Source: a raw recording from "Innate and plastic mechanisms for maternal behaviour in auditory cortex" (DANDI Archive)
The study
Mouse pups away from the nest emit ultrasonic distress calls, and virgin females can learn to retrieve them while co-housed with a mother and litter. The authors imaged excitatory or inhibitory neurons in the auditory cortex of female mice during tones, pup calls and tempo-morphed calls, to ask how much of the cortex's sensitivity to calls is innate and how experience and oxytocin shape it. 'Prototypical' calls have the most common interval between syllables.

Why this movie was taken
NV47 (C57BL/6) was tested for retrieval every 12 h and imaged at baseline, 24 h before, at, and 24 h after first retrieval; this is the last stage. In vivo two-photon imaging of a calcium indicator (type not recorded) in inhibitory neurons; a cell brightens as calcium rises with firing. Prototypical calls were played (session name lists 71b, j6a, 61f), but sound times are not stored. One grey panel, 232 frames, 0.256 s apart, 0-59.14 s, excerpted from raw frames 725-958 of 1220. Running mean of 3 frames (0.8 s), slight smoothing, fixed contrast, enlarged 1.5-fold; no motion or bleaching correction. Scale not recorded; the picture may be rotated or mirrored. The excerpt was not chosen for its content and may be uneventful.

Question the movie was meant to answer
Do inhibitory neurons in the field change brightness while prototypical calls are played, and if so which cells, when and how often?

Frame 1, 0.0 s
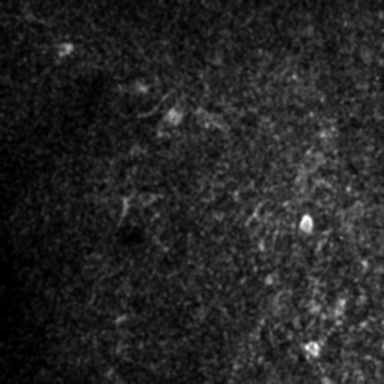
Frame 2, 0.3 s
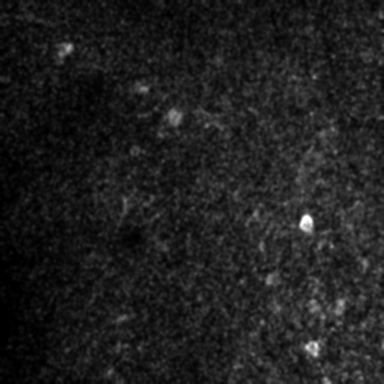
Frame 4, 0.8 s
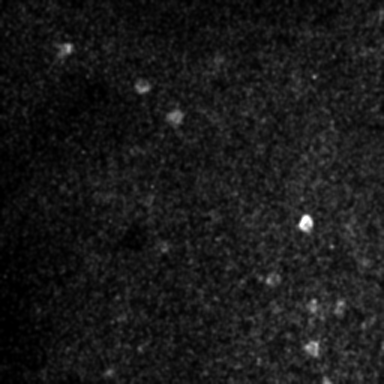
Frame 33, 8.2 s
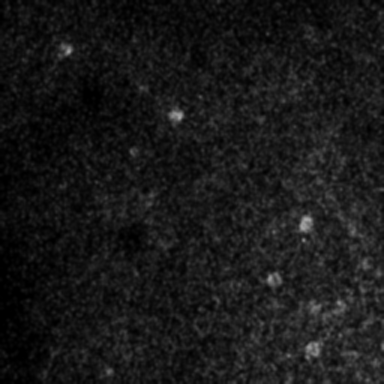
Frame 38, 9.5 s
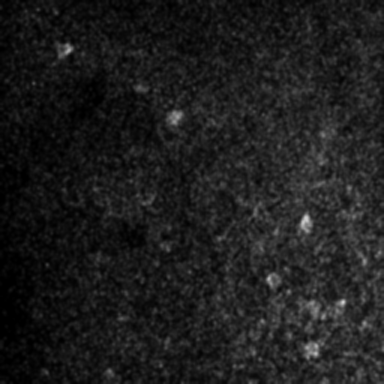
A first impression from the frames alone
Two widely separated interneurons rise and fall together while cells between them do not. The upper soma dims and brightens with the brightest cell near 2.3, 4, 12, 20, 37, 49 and 55 s (correlation 0.84, no lag, in the summary). The mid-field cell beside it and the neighbour of the brightest cell follow only weakly. The pair also co-varies in other recordings of the field (0.79 at the same stage, 0.67 at 24 h before first retrieval), which suggests stable shared input or a shared subtype that predates retrieval (inference).

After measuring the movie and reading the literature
Two distant inhibitory cells repeatedly brighten together
In one mouse's auditory cortex, two well-separated inhibitory neurons brightened and dimmed together more closely than any other measured pair in three one-minute recordings, two a day after she first retrieved pups and one, less steadily, a day before; the cause is untested and such pairing is known for cortical inhibitory neurons.

Two inhibitory neurons, more than half a field apart, brighten and dim together in the auditory cortex of one virgin mouse. In 3 of 3 one-minute recordings of this field they are the most correlated of 153 pairs: 0.83 and 0.77 a day after first retrieval, 0.67 a day before. In none did 2,000 surrogate sets, searched for their best pair, reach these values.

What could not be tested comes first. Sound times, pupil, running and cell type are not stored, so the cause is inferred throughout. The paper could not be opened.

Artefacts were tested. The picture shifts by at most 1.3 pixels, and regressing out shift, neuropil and five steadier somata leaves 0.80. The bright cell is clipped in many frames, yet a nearly unclipped ring around it gives 0.78. The running mean is not responsible: non-overlapping averages give 0.82-0.83, and their differences 0.59. Excerpting may flatter the size, because the coupling varies within a minute.

Several measurements narrow the claim. In the third quarter of the main movie the pair ranks only 20th. The earlier recording has no coupling in its first quarter (0.03), then 0.63, 0.88 and 0.89, and its peak-matching, 6 of 9, lies within chance, against 8 of 8 in the main movie. The reader's 2.3 s is not a peak, and the upper cell is small at 37 s.

The pair is not alone after retrieval. Of 16 other somata, 5 in the main movie and 3 in the second exceed 0.5 with both cells; before retrieval, none do. Removing the mean of the other cells leaves 0.58, 0.59 and 0.64, so a purely global signal is not enough. The field's correlation structure is moderately stable across recordings.

Shared state or network input, reaching some interneurons more than others, fits best. A fixed response to regular sounds does not suffice: neuropil repeats near 10 s, perhaps the call cycle, but subtracting each trace's 10-s average leaves 0.83, 0.75 and 0.68. Variable call responses and a private input to the pair remain open.

The nearest opened paper, PMC6557841, reports strong coupling within interneuron types in visual cortex, with uncoupled cells beside them; PMC9279161 links such coupling to transcriptomic type. Distant pairs as strong occur here in a pup-naive mouse. What is left as new is one pair, in one mouse, staying top-ranked before and after retrieval. Coupling before co-housing was not examined.

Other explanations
1. Shared response to the calls (about 17% as main cause). Neuropil autocorrelation peaks at 10.0 s in all three movies (0.36, 0.27, 0.42), possibly the sound cycle (inference). For: in the second +24 h movie B and U both rise in the same part of the 10-s fold, and neuropil precedes B by about 1 s (r 0.50). Against: removing each trace's 10-s average leaves 0.83, 0.75, 0.68, and 10 s is not the best period of B or U. In the -24 h movie 10 s is not the best neuropil period by folding either (10.4 s). Responses varying between calls are not excluded.
2. Specific coupling or private input to this pair, e.g. gap junctions (about 12%). For: residual 0.5-0.6, and no other soma above 0.5 with both at -24 h. Against: other members at +24 h, wide separation. Untestable at 3.9 Hz with a running mean.
3. Purely global arousal or movement (about 8%). Against: jitter speed r -0.02 to 0.26 and neuropil 0.11-0.32 with the pair, several cells flat, residual coupling. Pupil and running not recorded.
4. Motion, focus, bleaching, neuropil spill, clipping or averaging (about 3%). Against: controls above. A faint unidentified spot at the left edge also follows U (0.55, 0.70, 0.36).

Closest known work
Nearest: PMC6557841 (opened, passages read). Two-photon imaging of identified interneurons in awake mouse V1: mean within-type zero-lag correlation 0.56 for PV, 0.28 for VIP; SST cells split into an uncoupled and a strongly coupled subtype; PV correlation stays strong within 200 um. Same: strong zero-lag coupling of separated interneurons beside uncoupled neighbours. Differs: visual cortex, known types; the passages read do not follow one pair across days. Left as new: one pair staying top-ranked in recordings before and after first retrieval, in one mouse.
PMC9279161 (opened, passages read): V1 interneurons typed by transcripts; correlations within a subclass, type or subtype exceed those across, and relate to the axis of state modulation. Same: selective co-variation by type and state. Differs: V1, typed cells.
PMC8387235 (opened, passages read): co-housed virgins, PVN units and auditory-cortex photometry; no interneuron pairs in the passages read.
PMC9534770 (abstract in a check only, not opened): ongoing and sound-evoked assemblies in mouse auditory cortex; not interneuron pairs.
'Cooperative subnetworks of molecularly similar interneurons' was recalled and searched but not returned: a lead only.

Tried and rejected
- Motion, focus, neuropil regression: correlation stays.
- Clipping of B: rejected by an unclipped ring and unclipped frames; at -24 h 211 of 230 frames had a clipped pixel, so only the ring (0.59) was usable.
- Running mean (3 or 5 frames): rejected by non-overlapping averages (0.82-0.83, 0.76-0.77, 0.66-0.68) and their differences (0.59, 0.57, 0.67); at -24 h the rank is then 1 or 2.
- Drift or bleaching: rejected by high-pass filtering; rank 1 in both +24 h movies at all widths, rank 2, 2, 1 at -24 h.
- Excerpting: a one-minute excerpt cannot be ruled out as flattering the size of r, since quarters vary (0.72-0.94; 0.64-0.94; 0.03-0.89); the full recordings were not available. Chance under smooth traces is rejected (0 of 2,000 in each).
- Fixed 10-s cycle: rejected for a fixed average response only.
- Isolated twosome: rejected at +24 h (5 and 3 of 16 others above 0.5 with both), not at -24 h (0 of 16).
- Unusual strength: rejected; a pup-naive mouse has distant pairs up to 0.84.

